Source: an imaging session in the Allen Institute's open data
# Motor cortex neurons switch on and off for minutes while a mouse wins a task it could hardly lose

For twenty minutes, one neuron in a mouse's motor cortex was coupled to a motorised water spout. The mouse won all 117 trials, although the task was made harder four times. It looks like mastery of a brain–computer interface. Yet the chosen neuron did little. Its signal was so noisy, and its threshold so low, that a simulated cell of constant brightness also wins every trial.

The large changes happened elsewhere in the circuit. Dozens of neurons that had no control over the spout switched on, stayed active for a minute or several, and fell quiet again, each largely on its own schedule. These bouts dwarfed the responses to tone, licking and water, and the size of those responses rose and fell with them. The session shows the set of active cells in upper-layer motor cortex changing within minutes, under little pressure to learn.

## The circuit and the experiment

Layer 2/3 of motor cortex combines sensory and other long-range input with local recurrent activity, and it feeds the deeper layers that command movement. A brain–computer interface asks whether reward can shape the activity of one chosen cell in this network, the conditioned neuron.

A preprint on this task reports that it can (Daie and colleagues, bioRxiv, 2026). Mice improved within tens of trials. The conditioned neuron increased its activity more than most of its neighbours, changed little in the pause before each trial, and moved the spout in brief bursts concentrated in the last second before reward.

Here, 182 neurons were imaged 150 µm deep in the primary motor cortex of a head-fixed, wild-type female mouse nearly five months old. A two-photon microscope recorded their calcium signals 58 times a second. The indicator was presumably delivered by injections made 99 days earlier. The records do not give the indicator, the cell type or the mouse's training history. A first attempt with the same conditioned neuron, a few minutes before, had earned five rewards in seven trials. The laser was then turned down, leaving the cells about a third as bright, and the threshold was reset.

On each trial the spout, or port, withdrew and a tone sounded. The port then stepped back toward the mouth whenever the conditioned neuron was brighter than a threshold, faster for brighter signals. Thirteen steps within ten seconds made water available at the next lick. Before another trial could begin, the signal had to stay below threshold for 0.2 seconds.

Activity is given below as percentage change from a cell's resting fluorescence. Each port step dimmed the whole image by about 4% for a seventh of a second. That artefact has been removed from the neural responses, as has most of the glow from the neuropil, the mesh of axons and dendrites around each cell. Between steps the whole field was about 3% brighter than in the pause, which may not be neural. All measurements come from this one session in one mouse.

## The conditioned neuron hardly needed to fire

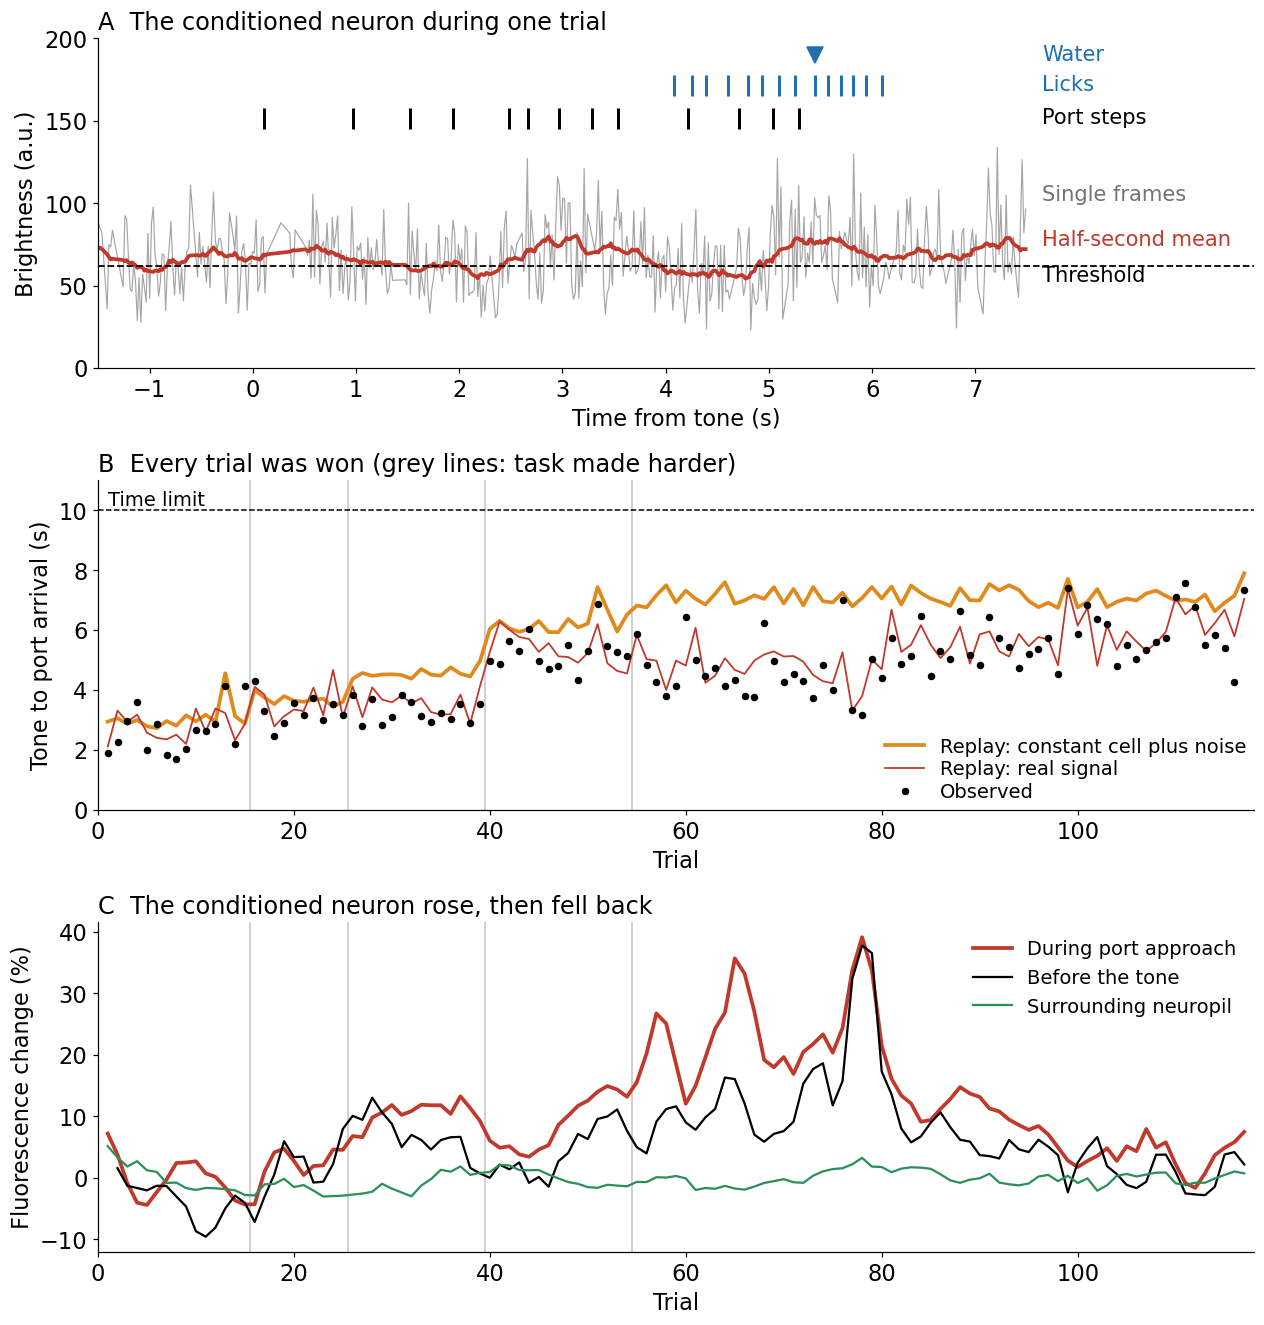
The conditioned neuron rested almost exactly at its threshold, which this task normally sets at the cell's median resting brightness. In the first 15 trials it averaged 59 brightness units against a threshold of 62, while single frames scattered by about 19 units. Some 42% of frames therefore counted as activity. About 86% of the variance in the control signal was flicker from one frame to the next. This is far faster than a calcium transient and is probably the noise of counting few photons under the weakened laser. The port advanced in a fairly steady patter of steps (panel A), unlike the late rush described in the preprint.

Replaying the recorded signal through a model of the controller reproduces the real arrival times well, with a correlation of 0.90 and a median error of 0.4 seconds. The same model shows what mattered. A cell frozen at its early brightness, with only the flicker added, wins all 117 trials and takes about 7.1 seconds at the hardest setting (panel B). The real signal with the flicker smoothed away wins only 6. The controller evidently reacted to single bright frames, and noise supplied plenty of them.

Over the first 55 trials, the rise above threshold needed for full speed was increased 3.6-fold. The median approach lengthened from 2.6 to 5.1 seconds but never exceeded 7.6. The neuron's activity could still hasten the water. It was not needed to obtain it.

## The conditioned neuron rose, gained nothing and fell back

The neuron did change (panel C). During the approach it was 24% brighter in trials 55 to 79 than in the first 15 trials, while the neuropil around it stayed level. Its response to the trial itself, measured against the moments before the tone, grew from 3% in the first third of the session, mostly the field-wide brightening, to 8% in the middle third. Both changes point in the direction that reward should favour, and the peak followed the last increase in difficulty.

Other observations argue against a learned skill. About 70% of the rise was also present before the tone, when it could not move the port. The rise did not last: over the final 38 trials it shrank to 7%, and the trial response returned to 3%. The neuron's timing contributed almost nothing, since shifting its signal by several seconds changes the mean replayed approach only from 4.7 to 4.8 seconds. After the task ended, the cell brightened again to 20%, though the whole field also rose by 5%. And 39 other neurons, none of which controlled anything, showed a larger rise over their own best 25 trials.

The extra activity also failed to pay. At the same difficulty, the port arrived in 4.3 seconds during the neuron's active stretch and in 5.5 seconds afterwards. But a brighter cell took longer to drop below threshold and release the next trial, 4.1 seconds after the water compared with 2.7. The mouse earned 5.3 rewards a minute while the neuron was up and 5.5 after it subsided.

One reading is that the circuit tried a sustained increase, got no more water for it and let it go. A simpler one is that the conditioned neuron went through a mild version of what its neighbours were doing anyway.

## Neurons switch on for minutes, largely independently

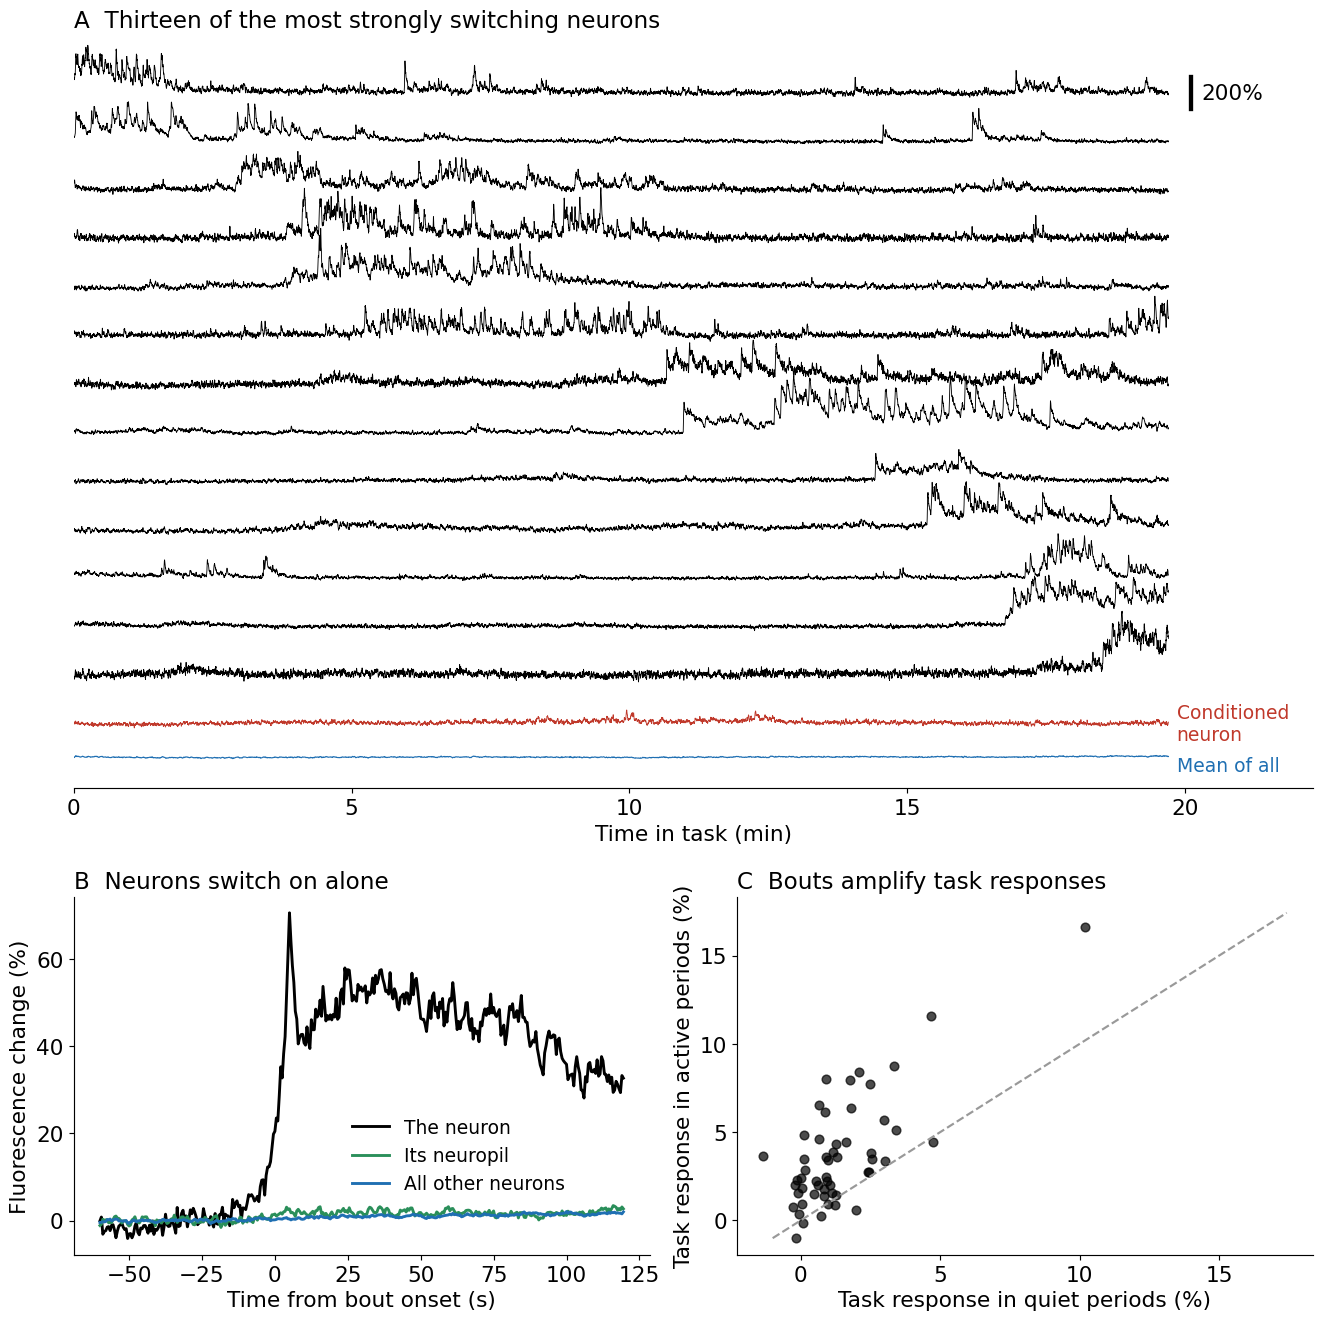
Some neurons lay nearly silent for ten minutes or more, then broke into repeated calcium transients that lifted their fluorescence by 200 to 300% (panel A shows strong examples). Others began the session active and faded. The average of all cells barely moved.

Of the 182 neurons, 81 had signals that stood clearly above the noise. In the median such cell, fluctuations slower than one cycle a minute made up 64% of the signal's variance, noise excluded. Across all 182 the figure was still 52%. The average response to the trial made up about 2%.

Fifty-six neurons, nearly a third of the population, had distinct bouts, meaning at least 30 seconds of raised activity in a cell whose fluorescence swung by 50% or more. About twenty were in a bout at a typical moment. The median bout lasted 95 seconds, and the middle half lasted between 57 and 177. A neuron's level on one trial predicted its level on the next with a correlation of 0.77. This fell to 0.41 five trials later and to about zero after twenty trials, a little over three minutes.

The bouts were largely private. On 68 occasions a neuron switched on after at least a minute without a bout. It brightened by a median of 37% over the next half minute, while its own neuropil and the other neurons each rose by about 1% (panel B shows the means). Onsets in different cells coincided little more often than chance would allow, and they did not gather after the increases in difficulty. The slow signals of two neurons had an average correlation of 0.01. There was a small common influence: the strongest shared pattern held 21% of the slow variance, where independent cells would give 17%.

A change in arousal or focus should affect many cells and the neuropil together, so neither explains this well, although neither was measured directly. Nor was a bout only a drifting baseline. Sharp transients, which typically decayed by half in one second, became about four times as frequent, rising from under one to about 3.4 a minute. The state also outlasted the task. Neurons that were unusually active in the last trials tended to remain so in the first minute of recorded rest (rank correlation about 0.4).

The cause is a guess. Something particular to each cell, such as its intrinsic excitability or the inhibition it receives, may wander over minutes and carry it in and out of firing range. A less welcome possibility is the indicator. Heavily expressed GCaMP, the usual calcium sensor, disturbs calcium channels and calcium handling in cultured cortical neurons (Yang and colleagues, Nature Communications, 2018). Three months of expression could have exaggerated the bouts here, and some cells did show tails lasting tens of seconds after large events. Only electrical recording could say how much of a bout is extra spiking.

## A neuron responds more strongly to the task during a bout

A neuron that switched on did not simply add activity unrelated to the trial. Of the 81 cells with clear signals, 53 followed the trial cycle. In 46 of these, the trial-locked response was larger when the cell was in an active period, judged from the neighbouring trials, than when it was in a quiet one (panel C). The median response was about three times as large, and still twice as large relative to the cell's raised brightness.

The shape of the response was partly kept. A neuron's profiles across the trial in its quiet and active periods had a median correlation of 0.50. Profiles shifted somewhat while the trials were lengthening. Once difficulty was constant, however, earlier and later trials agreed about as well as alternating trials did, with correlations near 0.6.

This suggests that each cell receives a fairly stable pattern of task input, and that its slow state decides how much of that input becomes visible output. The spike threshold would produce such amplification, because a cell sitting closer to it turns the same input into more spikes. A calcium indicator that responds more steeply at higher calcium would do so too. Alternatively, a spell of stronger task input could itself cause the bout.

## Early neurons keep time with the start, late neurons with the tongue

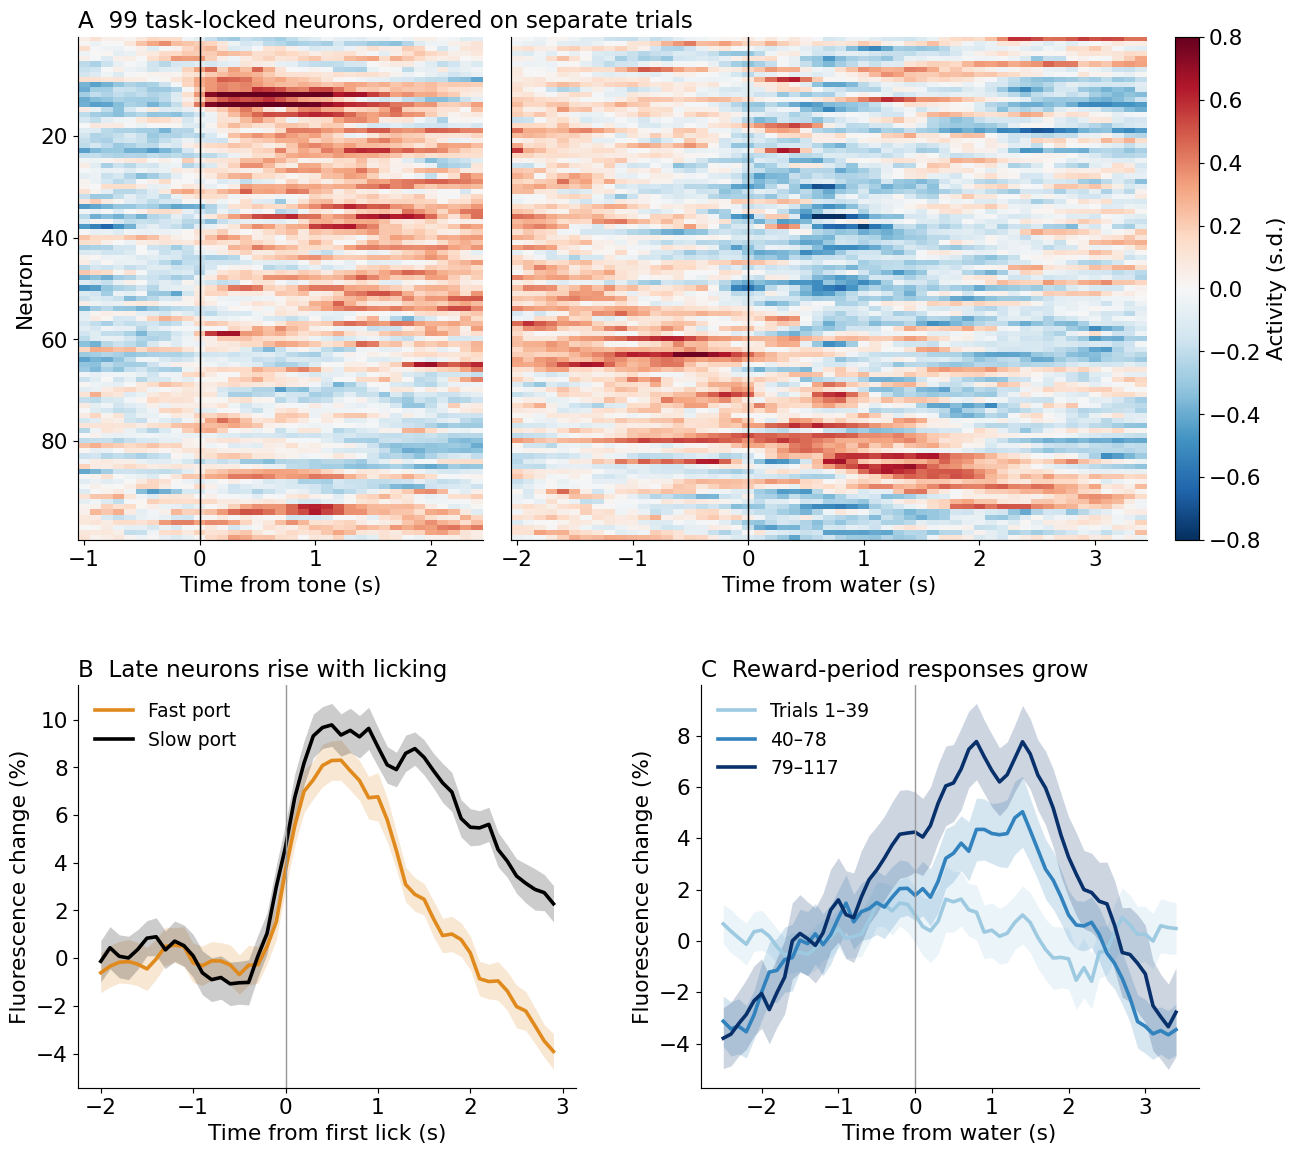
The trial cycle modulated 99 of the 182 neurons (54%) beyond chance. About 70 remain when the field-wide brightening and apparent brain movement during licking are strictly discounted. The modulation was usually small, a median of 8% from trough to peak, though it reached 56% in one cell. Of the 99, 26 peaked within a second of the tone, 38 in mid-approach, 12 late in the approach and 20 in the two seconds after water. Only three peaked during the remaining pause. The broad order held on separate trials (panel A). The mid-approach group is the least secure, because its weak signal resembles the field-wide brightening, and fewer than 20 cells remain without it.

The early neurons peaked about half a second after the tone, however long the approach turned out to be. As a group they responded on nearly every trial and did not habituate: their response was 8% in the first third of the session and 11% in the last. The two strongest reached half their peak 0.2 and 0.3 seconds after the port began to withdraw. The tone followed the withdrawal by only 0.18 seconds, so these cells could be signalling the sound, the moving port or a movement made in reaction.

The late neurons shifted with the trial. They peaked 2.9 seconds after the tone when the approach took about 3 seconds, and at 4.8 seconds when it took nearly 6. Licking shifted in the same way. The mouse touched the port before it arrived on 101 of 117 trials. Its first contact slid from 2.1 to 3.8 seconds after the tone as the port slowed, yet on those trials it typically came at the ninth of the thirteen steps, both before and after the slowing. That may simply be where the port came within reach of the tongue.

The late neurons rose sharply at this first contact, reaching half their peak within about 0.05 seconds of it (panel B). The time of the first lick predicted 15% of their combined variance on held-out trials, the port's arrival a similar 12% and the tone much less. They therefore follow licking or the nearness of the port rather than a timer, and the sharp rise at contact favours licking. They did not treat all licking alike, however. They rose by 9% when the mouse began licking for an approaching reward and by only 3% when it resumed licking between trials. Expectation, or the longer reach of the tongue, could account for the difference.

## Responses around the reward grew during the session

The 20 neurons that peaked after water showed almost no response as a group at first. Relative to the pause before the tone, their response was 1% in the first third of the session, 4% in the second and 7% in the last (panel C). It grew in 15 of the 20 cells. Bouts probably account for part of this. The cell whose response grew most had entered a large bout, and cells whose overall activity clearly rose gained about twice as much as the rest. Licking just after the water barely changed, from about seven licks to six, but licking before it rose from about five to eight.

This finding is tentative. The growth remained after allowing for trial length, but it was not reliable within the last 63 trials, when difficulty was constant. The late-session response also began before the water came. These neurons may signal the end of a wait that had become longer, or a change in mouth movements as thirst eased.

## A readout of early trials does poorly on later ones

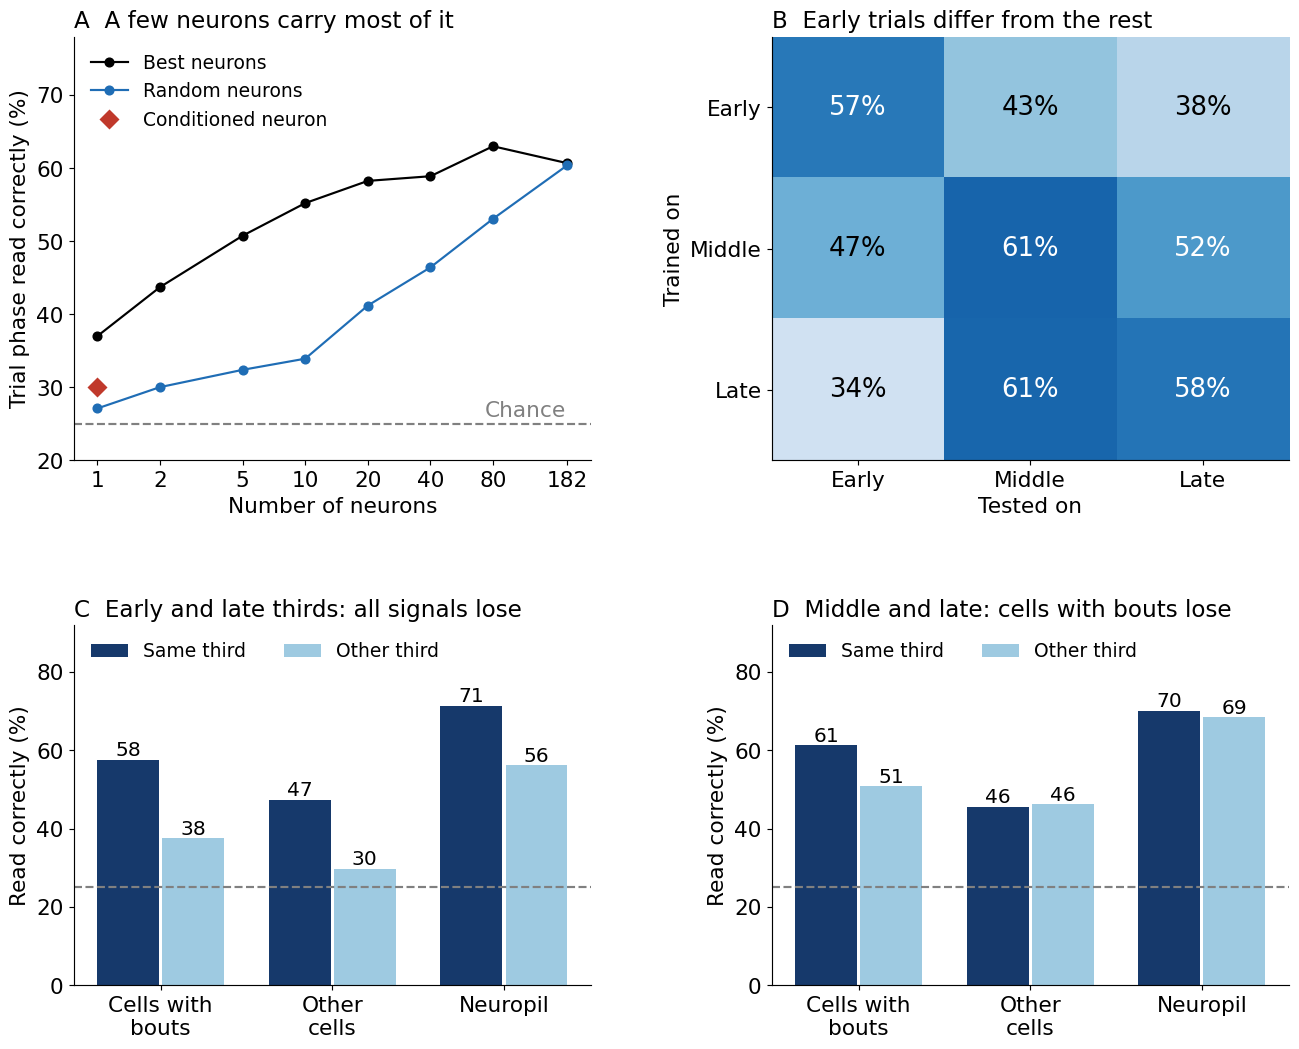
The population could distinguish four moments of a single trial: the pause, the start, the end of the approach and drinking. From 0.8 seconds of activity, a linear readout named the right one 60% of the time on held-out trials, against 25% by chance. The neuropil alone did better, about 75%, though it includes the field-wide brightening and any movement of the brain. The best ten neurons gave 55%, about as much as 80 picked at random (panel A). The conditioned neuron alone gave 30%, close to an average cell.

The useful pattern changed (panel B). A readout trained and tested within the same third of the session averaged 59%. It fell to 51% on an adjacent third and to 36% between the first and last thirds, roughly 13 minutes apart. Bouts are probably not the main cause of this large loss. Cells without bouts lost nearly as much as cells with them, and the neuropil lost too (panel C). The likelier cause is the trial itself, whose approach lengthened from 3.0 to 5.5 seconds while licking changed with it.

Between the middle and last thirds, which had similar trial lengths, the whole population lost only a few points. Here the bouts did seem to matter: cells with bouts lost ten points and the other cells none (panel D). A readout that relies on a cell in mid-bout would lose its signal when the bout ends. A network model has shown that slow changes in excitability can make neural ensembles drift across days (eLife, 2024; PMC11076042). This session hints at something similar on a scale of minutes, without establishing the mechanism.

## What this session adds

The trial structure was represented in this patch of cortex by cells tied to the start, to licking and to reward. Which cells expressed it strongly varied with a slow state that was mostly each cell's own and lasted a minute or a few.

That matters for experiments on single-neuron learning. A neuron that climbs over twenty or thirty trials looks conditioned, but here many neurons did so with no control over reward. The same wandering might be the raw material of learning, offering active cells that reward could then hold in place. That idea remains a guess. In this session the conditioned neuron's rise brought no extra water, and the rise did not last.

